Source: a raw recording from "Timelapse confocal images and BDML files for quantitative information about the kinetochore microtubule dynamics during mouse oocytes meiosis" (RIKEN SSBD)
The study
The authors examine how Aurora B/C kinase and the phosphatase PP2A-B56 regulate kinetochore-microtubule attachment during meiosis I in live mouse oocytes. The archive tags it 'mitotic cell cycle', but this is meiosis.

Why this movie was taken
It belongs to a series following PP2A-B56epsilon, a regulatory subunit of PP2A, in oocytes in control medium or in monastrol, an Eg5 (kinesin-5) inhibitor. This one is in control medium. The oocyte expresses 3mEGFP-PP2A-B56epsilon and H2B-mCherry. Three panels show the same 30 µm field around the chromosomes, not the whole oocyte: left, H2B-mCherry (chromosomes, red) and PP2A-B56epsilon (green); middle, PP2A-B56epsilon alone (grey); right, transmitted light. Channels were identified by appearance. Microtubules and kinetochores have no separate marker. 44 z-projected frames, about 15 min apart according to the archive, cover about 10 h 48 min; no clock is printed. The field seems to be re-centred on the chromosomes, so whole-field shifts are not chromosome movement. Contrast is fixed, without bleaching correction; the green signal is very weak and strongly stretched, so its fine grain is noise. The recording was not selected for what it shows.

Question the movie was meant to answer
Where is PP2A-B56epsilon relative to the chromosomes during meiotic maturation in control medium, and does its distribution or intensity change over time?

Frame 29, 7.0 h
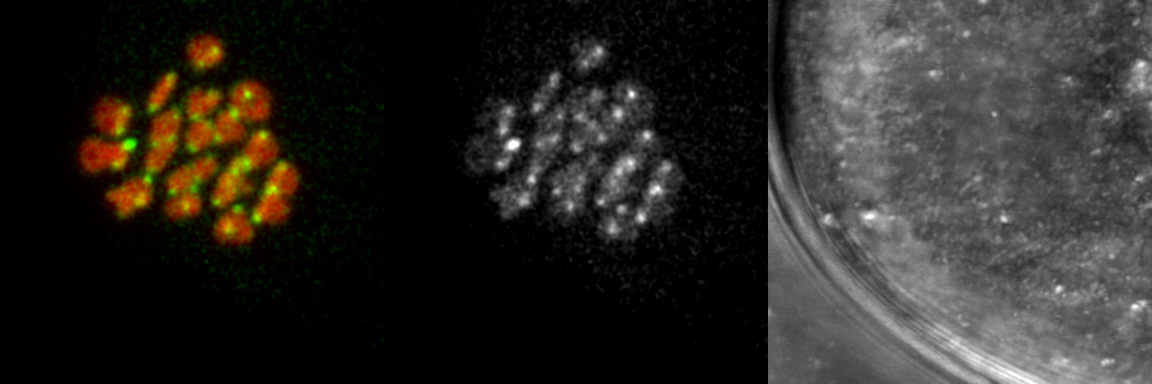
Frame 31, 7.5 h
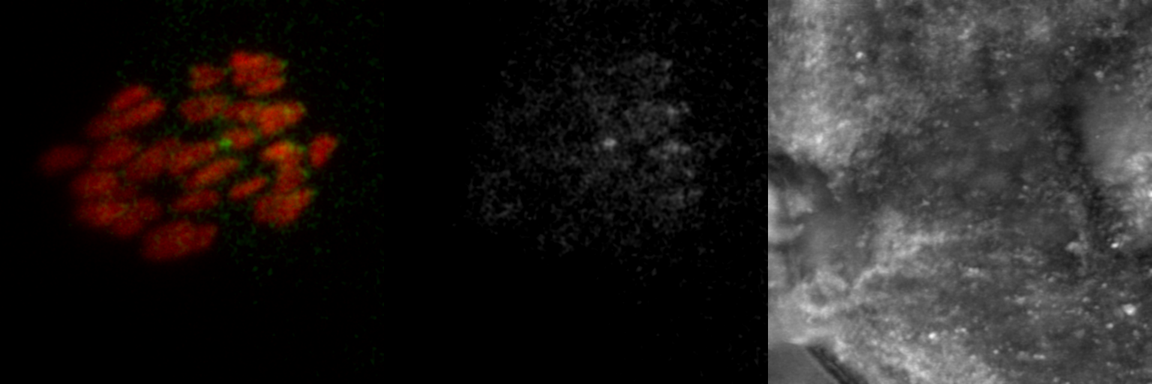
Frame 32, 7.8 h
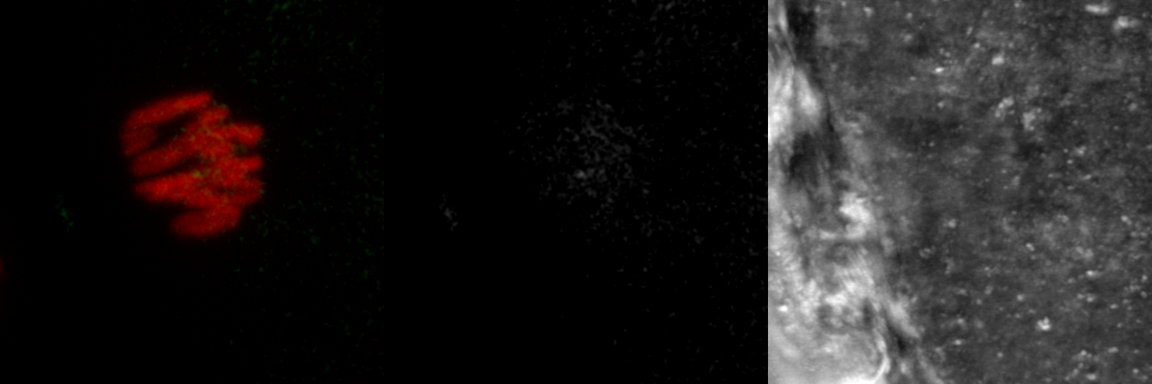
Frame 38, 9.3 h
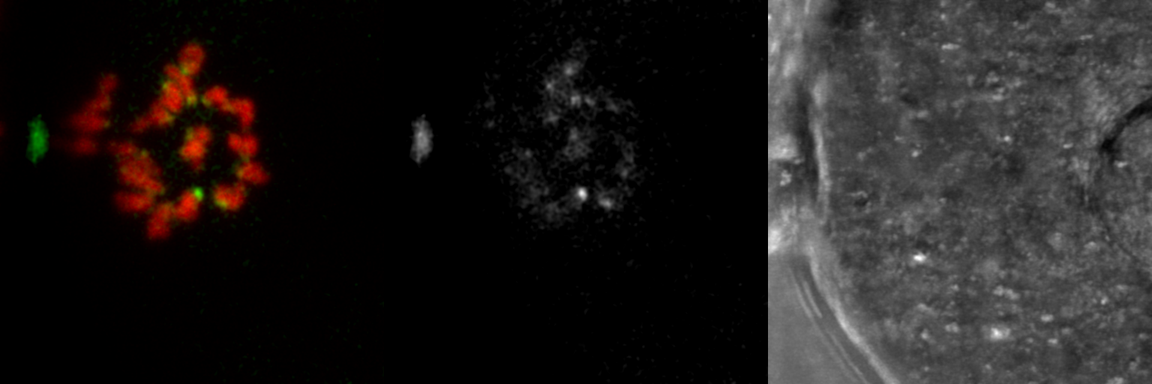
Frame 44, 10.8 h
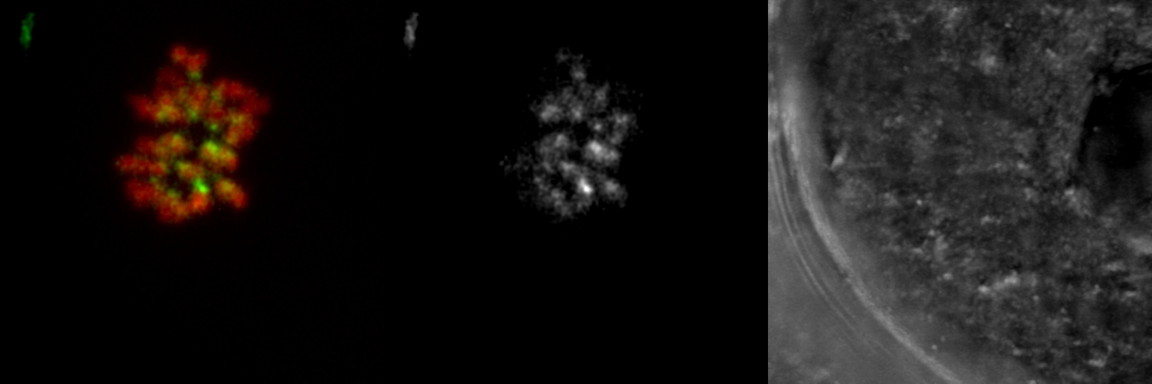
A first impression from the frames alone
A compact H2B-free PP2A-B56epsilon body appears at the division site while the chromosomes are nearly empty of the phosphatase. Seen: a body roughly 3 µm wide and free of H2B-mCherry lies beside the retained set at 8.5 h, is brightest at 8.8 h when the dyads carry only a few faint puncta, lies between the two chromosome sets at 9.0 h, becomes a narrow rod by 9.3-9.5 h and is visible again at 10.8 h. The change from broad to narrow fits compaction of a central spindle into a midbody. Inference: part of the phosphatase may relocate from centromeres to the midzone as the furrow closes, much as the chromosomal passenger complex does, and act in abscission timing. An overexpression aggregate trapped in the bridge remains possible.

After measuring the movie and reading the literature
Tagged phosphatase subunit at egg–polar body boundary
In the one dividing mouse egg available, a tagged subunit of the phosphatase PP2A forms a compact body without DNA label, about 3 µm long, between the egg and its first polar body and is still there about three hours later; its place and timing fit the leftover bridge called the midbody, but no midbody marker was imaged.

What would settle this is missing: no midbody marker, no GFP-only oocyte and no second dividing oocyte. Everything below is one division in one cell.

When a mouse oocyte completes meiosis I it divides very unequally, and the bridge between egg and polar body is filled by the remains of the central spindle, the midbody. The first reader saw PP2A-B56epsilon there, and the pixels agree. A green body without histone is found in 10 of the last 12 frames, from 8.0 h to the end. In all 4 frames where both chromosome sets are detected it projects between them, though up to 6.4 µm off the joining line, measured against a polar body set cut by the edge. In 5 informative frames its long axis follows the local cell boundary. No equally bright body occurs in frames 4-32, nor in 41 frames of the monastrol oocyte, which never divides; at lower thresholds diffuse cytoplasm prevents the test.

Meanwhile the retained chromosomes fall from a mean green of 56 to 4.4 within two frames and recover to 32. At 8.8 h the body holds more displayed signal than all retained chromatin, so the reader's contrast is real, though clipping exaggerates it.

Two details do not hold. The body does not steadily narrow: it is narrow, then broad, then narrow, so tilt of a plate or ring under z-projection explains the shapes as well as compaction does. Its brightness over time cannot be used, since it meets the field edge and its depth is unknown.

The best explanation is a midbody and then its remnant, about 75% likely. Place and timing match MKLP1-GFP in live mouse oocytes, which sits between egg and polar body 3 h after anaphase onset. A docking partner is plausible: B56epsilon binds phosphorylated Cyk4/RACGAP1, present at the oocyte midbody. The main rival is an aggregate of the triple-GFP protein caught in the bridge; single spots far brighter than their neighbours in both movies show that the tagged protein can accumulate unevenly.

Transfer from centromeres is not shown. When the chromosomes have emptied, only a small faint spot marks the midzone, so recruitment from cytoplasm is equally possible. A role in abscission is speculation.

The nearest paper opened places other B56 subunits at the central spindle of worm oocytes. What is left as new is B56epsilon at the mouse egg/polar-body boundary, lasting about 3 h. I found no report of it, but the likely source paper could not be read. It is a new case of a known kind.

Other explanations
1. Overexpression aggregate or GFP-rich material trapped in the bridge (about 15%). For: overexpressed triple-GFP tag; irregular outline in 35-37; unusually bright single spots, 2-9 times the median local peak, occur on the chromosomes in both movies, so uneven accumulation of the tagged protein does happen. Against: no equally bright H2B-free body before anaphase or in the undivided oocyte, and consistent alignment with the boundary. Not excluded without a GFP-only control; a real midbody pool and aggregation could also coexist.
2. Autofluorescent or dead material between egg and polar body (about 5%). Against: red 0-2 within it. Green-only debris is not excluded.
3. Unconcentrated cytoplasm in the bridge (about 3%). Against: cytoplasm is at display zero.
4. Stray chromosome or kinetochore (below 2%). Against: no H2B.
5. For the source of the pool: recruitment from cytoplasm or new synthesis is at least as likely as relocation from centromeres.

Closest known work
Nearest, PMC7787666 (opened): in C. elegans oocytes the B56 subunits PPTR-1 and PPTR-2 go to the anaphase I central spindle through BUB-1. Same: B56 between separating chromosomes in female meiosis I. Differs: worm, other subunits, and the PP2A scaffold signal disappears by late anaphase. Left as new: B56epsilon, mouse, and persistence at the egg/polar-body boundary for about 3 h, in one oocyte.
PMC5586252 (opened): phosphorylated Cyk4 binds B56epsilon; B56beta/gamma/epsilon knockdown disturbs furrow and RhoA zone in cultured cells. The passages read show no image of B56epsilon at a midbody.
PMC7108865 (opened): cites Bastos 2014 for KIF4A-PP2A-B56 at the anaphase central spindle of cultured cells; Bastos was not opened.
PMC10654508 (opened): mouse oocyte midbody and remnant, same place and timing; no PP2A in the passages read.
PMC10979585 (opened): KIFC3 is at centromeres at metaphase I, midbody at telophase I, and near centromeres again at metaphase II in mouse oocytes. Same sequence of places, different protein.
PMC6398977 (opened): B56 isoforms at centromere and kinetochore; no midbody result in passages read.
PMC7072534, PMC12357305 (opened): reviews; B56 at the oocyte midbody not reported in passages read.
PMC6778137 (opened): midbody interactome dominated by PP1; cites PP2A in cytokinesis.
PMC8013787 (opened): PP2A at centromeres in meiosis II; no midbody result in passages read.

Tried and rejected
Red bleed-through or chromatin: rejected, red 0-2 in the body. Pre-existing object: no body of this brightness in frames 4-32 at threshold 20, but the field is only 30 µm and moves, and lower thresholds are swamped by cytoplasm. Brightness kinetics: rejected (edge, projection). Monotonic compaction: rejected. Direct centromere-to-midzone handover: axial profiles of frames 31-33 show no midzone peak in frame 32, and raised gain shows only a small faint spot.
Came out weakly: alignment with the local boundary is informative in 5 frames only; the body is up to 6.4 µm off the line between sets.
PROJECTION: the movie is a z-projection, so position between the sets is in two dimensions only; the body could lie above or below the bridge. Projection cannot create a green body without green signal, but it can alter width and tilt. Clipping of dim signal exaggerates the contrast with cytoplasm and chromosomes and sets the apparent size.
Checks failed on an import and were rerun as 12 and 13. Bastos 2014 could not be searched again.

